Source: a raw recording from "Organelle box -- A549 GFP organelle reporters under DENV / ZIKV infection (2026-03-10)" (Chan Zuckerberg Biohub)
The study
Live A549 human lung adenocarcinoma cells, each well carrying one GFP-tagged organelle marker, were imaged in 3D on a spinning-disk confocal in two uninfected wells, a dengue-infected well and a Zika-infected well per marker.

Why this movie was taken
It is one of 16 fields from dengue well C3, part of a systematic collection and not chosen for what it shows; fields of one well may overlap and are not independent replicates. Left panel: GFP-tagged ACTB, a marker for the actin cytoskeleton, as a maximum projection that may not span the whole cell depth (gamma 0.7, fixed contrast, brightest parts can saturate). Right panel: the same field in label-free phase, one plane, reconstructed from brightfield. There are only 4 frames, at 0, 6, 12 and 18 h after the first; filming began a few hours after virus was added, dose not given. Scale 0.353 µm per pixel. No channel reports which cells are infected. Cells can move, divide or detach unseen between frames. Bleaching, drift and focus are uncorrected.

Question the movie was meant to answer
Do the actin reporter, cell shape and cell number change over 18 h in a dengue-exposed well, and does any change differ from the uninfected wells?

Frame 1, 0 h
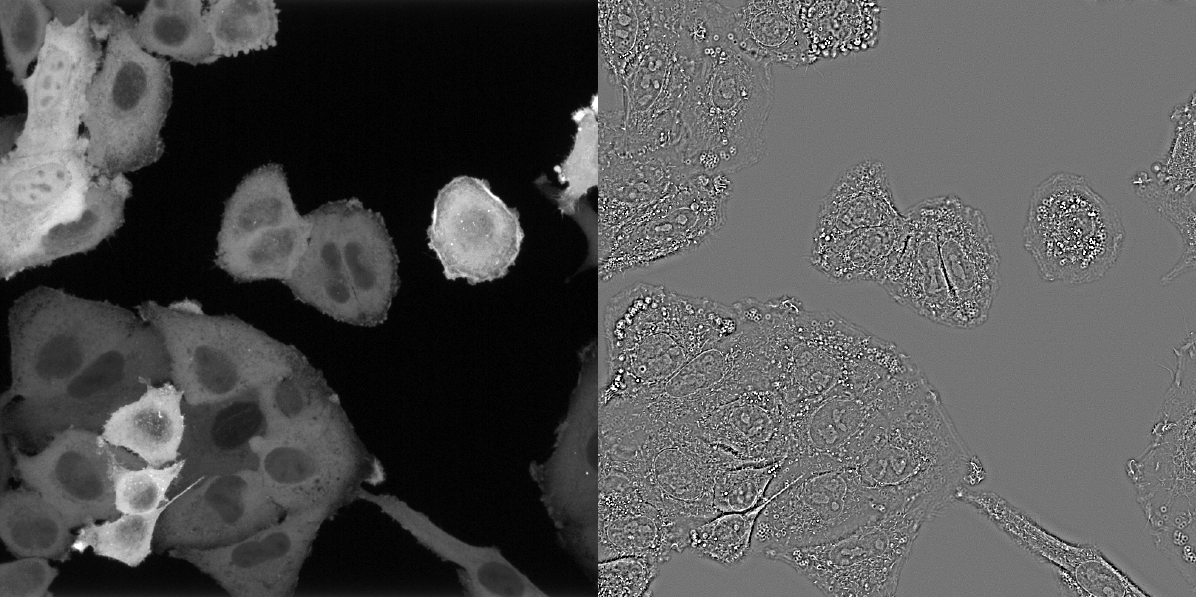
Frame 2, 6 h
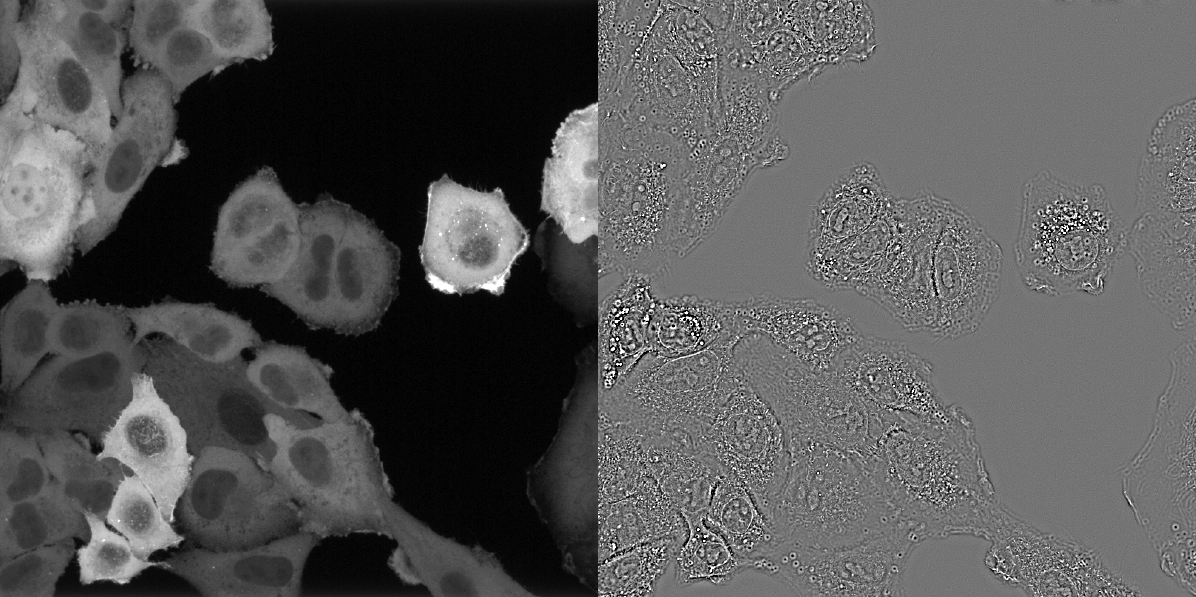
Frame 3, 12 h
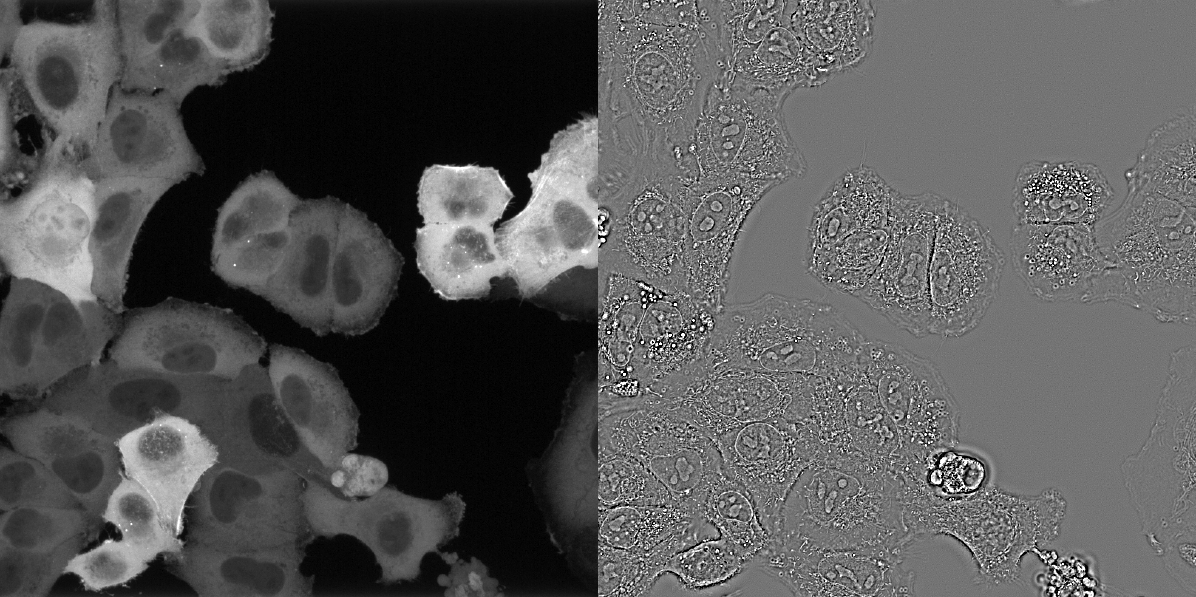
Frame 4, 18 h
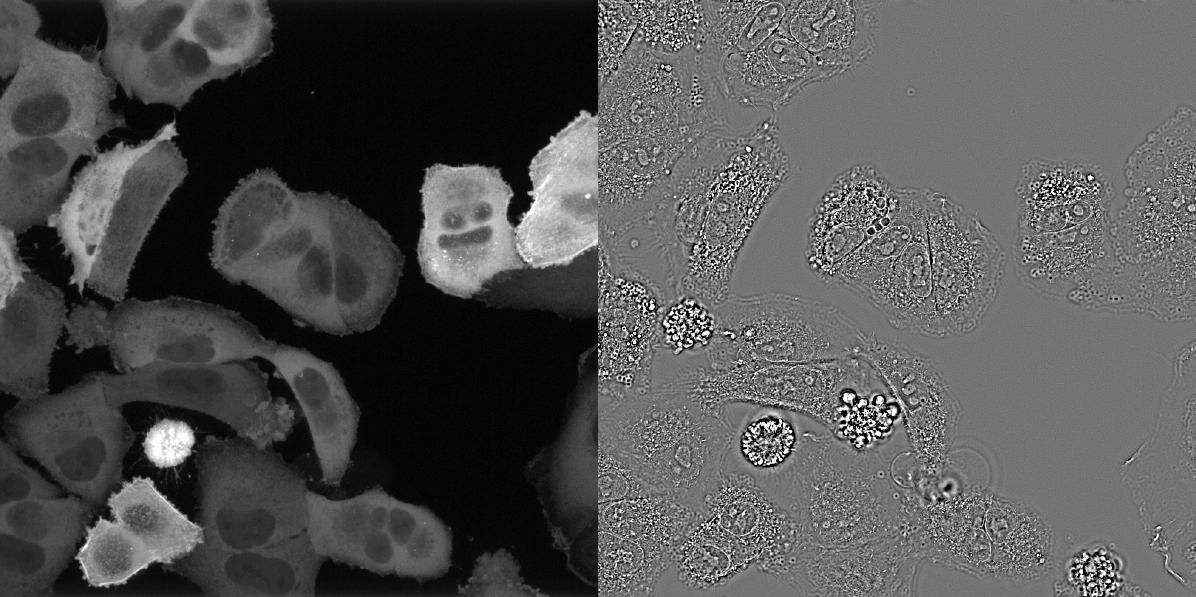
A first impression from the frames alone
A cell with a GFP-ACTB filament or punctum network over its nucleus is the one that later rounds up. The frames show a mottled, thread-like GFP-ACTB texture across this cell's dark nucleus. It is clearest at 6 h and still present at 12 h, and similarly bright neighbours show it less. At 18 h a GFP-rich, knobby ball on sparse retraction fibres stands in its place. Nuclear actin filaments and perinuclear actin assembly are known stress or signalling responses, so this could precede injury. The simpler reading is apical microvilli or ridges, visible because the nucleus beneath is dark in a projection. The identity of the ball with this cell is inferred across a 6 h gap.

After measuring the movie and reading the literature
Actin threads over nucleus before a cell balls up
One bright cell in a dengue-exposed well shows unusually clear actin threads and dots over its nucleus and hours later has probably shrunk into a knobbly ball, but of about 13 bright cells with such texture, half of them or so outside this field and some uninfected, it is the only one seen to do so, so no link is shown.

What cannot be tested here comes first. There is no z-stack, so threads in the nucleus and threads on the surface cannot be separated. No channel marks infection or death, and one cell cannot show that a texture predicts anything.

What is seen. The uppermost bright cell of the lower island carries GFP-actin texture over its nucleus in 3 of 3 earlier frames: spots at 0 h, curved threads at 6 h, mainly dots at 12 h. Relative contrast is 0.103, 0.138 and 0.115, about twice its cytoplasm. In absolute units, however, nucleus and cytoplasm vary equally (SD ratios 1.04, 0.99, 1.02). The projection over a dark nucleus therefore supplies the excess in relative contrast. That is what surface texture would give, although nuclear filaments are not excluded.

Evidence for something special. After scaling for shot noise, the 6 h nucleus is the strongest of 54 bright nuclei (0.073 against a median of 0.041), and its nuclear variation relative to cytoplasm is above the bright-cell median. A different correction, for brightness and nuclear darkness, puts it at +2.6, behind one uninfected nucleus. The two corrections disagree on rank; both leave it unusual.

The ball. It lies wholly inside the cell's 12 h outline, 3 um from the old nuclear centre, and both lower bright cells remain. Identity is very likely, though inferred across 6 h. Retraction fibres do not show injury: rounded mitotic cells in control and dengue fields have them, some with a visible plate. This ball is smaller (16 um against 21 in two controls), knobby, coarser in phase and without a visible plate, so a blebbing, dying cell is more likely than mitosis. Saturation leaves doubt.

What fails is the link. About 13 bright cells in four movies show texture above 0.088 before 18 h, five of them uninfected. Only 1 of these 13, the target, was seen to become a knobby ball (matched by eye). The bright lower neighbour and the right-hand bright cell reach 0.113 and 0.110 and are alive at 18 h. Precursors of the other blebbing bodies were not identified, so the converse, death without texture, is untested.

Literature. The nearest opened paper reports nuclear actin bundles before ferroptotic rupture, with nuclear probes and frequent frames; DNA damage also induces them. Microvilli are scored in projections of cultured cells, and ridges can shorten to dots. Nothing here extends these beyond an unproved order of events in one cell. The record has no paper.

Verdict: the texture is real and strong, exclusivity is overstated, and neither prediction of rounding nor a dengue effect is supported.

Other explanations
1) Intranuclear GFP-actin filaments or clusters, about 10%. For: strongest noise-scaled nuclear signal of 54; curved threads; nuclear variation relative to cytoplasm above the median. Against: rim arc, similar dots in uninfected cells, form change over at least 12 h. Deciding test: z-stack or nuclear actin probe; cannot be run.
2) Actin remodelling over the nucleus that precedes death, about 7%. For: one case in the right order. Against: about 12 of 13 textured bright cells did not become such a ball. Precursors of the other blebbing bodies in DENV_0 and DENV_5 were not identified; nuclei near those in DENV_0 were mostly 0.04-0.05, with two detections of 0.08 and 0.11.
3) Pre-mitotic surface change, about 5% for the link; the ball itself mitotic about 20%. Control and dengue rounded cells also have retraction fibres and 3 show a plate, so fibres are not evidence of injury.
4) Noise or display alone, about 3%: noise-scaled signal stands out at 6 h, but thread shape at this resolution was judged by eye. Projection and dark background strongly shape how visible the texture is.
5) Dengue effect: not supported; similar texture in uninfected wells, infection of this cell unknown, one dengue well.

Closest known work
PMC12727941 (opened, passages), nearest: nuclear F-actin bundles form in HT-1080 cells about 90 min into drug-induced ferroptosis, last about 90 min more and disassemble with membrane rupture; altering actin polymerisation in the nucleus did not change sensitivity. Same: actin threads in the nuclear area before death. Differs: nuclear chromobody, phalloidin, z-stacks, 5-20 min frames; no virus.
PMC4577826 (opened, passages): DNA damage gives nuclear actin filaments and clusters, with nuclear-targeted probes. Differs: our probe is not nuclear, depth unknown.
PMC5400502 (opened, passages): maximum projections of JEG-3 cells, microvilli scored by ezrin and F-actin. Same: microvilli visible in projection; differs: cell line, stain.
PMC4309568 (opened, passages): zebrafish apical microridges shorten to puncta before cytokinesis. Same: ridges to dots; differs: tissue, division.
PMC5713361 (opened, passages): review, actomyosin contraction and blebbing in apoptosis; fits the ball.
PMC4999551 (search result only): nuclear F-actin in cytomegalovirus infection.
Left as new: only the unproved order of events in one A549 cell.

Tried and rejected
Nucleus detection also picked up gaps between cells (highest raw values); filtered by brightness and nucleus/cytoplasm ratio, gallery checked (one gap left, removed by the cut). Two scripts failed on coding errors and were rerun (28, 40). The pixel-correlation measure in a check was not used, being sensitive to shading. Integrated GFP as identity test dropped: a projection does not conserve signal and the ball saturates. First footprint overlap (48%) was wrong because the dark nucleus was left out of the mask; corrected in a check. Sizes for un2_2 low and DENV_5 in a check merged with neighbours, not used; un2_2 measured 26.4 um and may include neighbouring parts. Zika movies and other controls not opened (limit 5); last search refused. Blind scoring was not done.

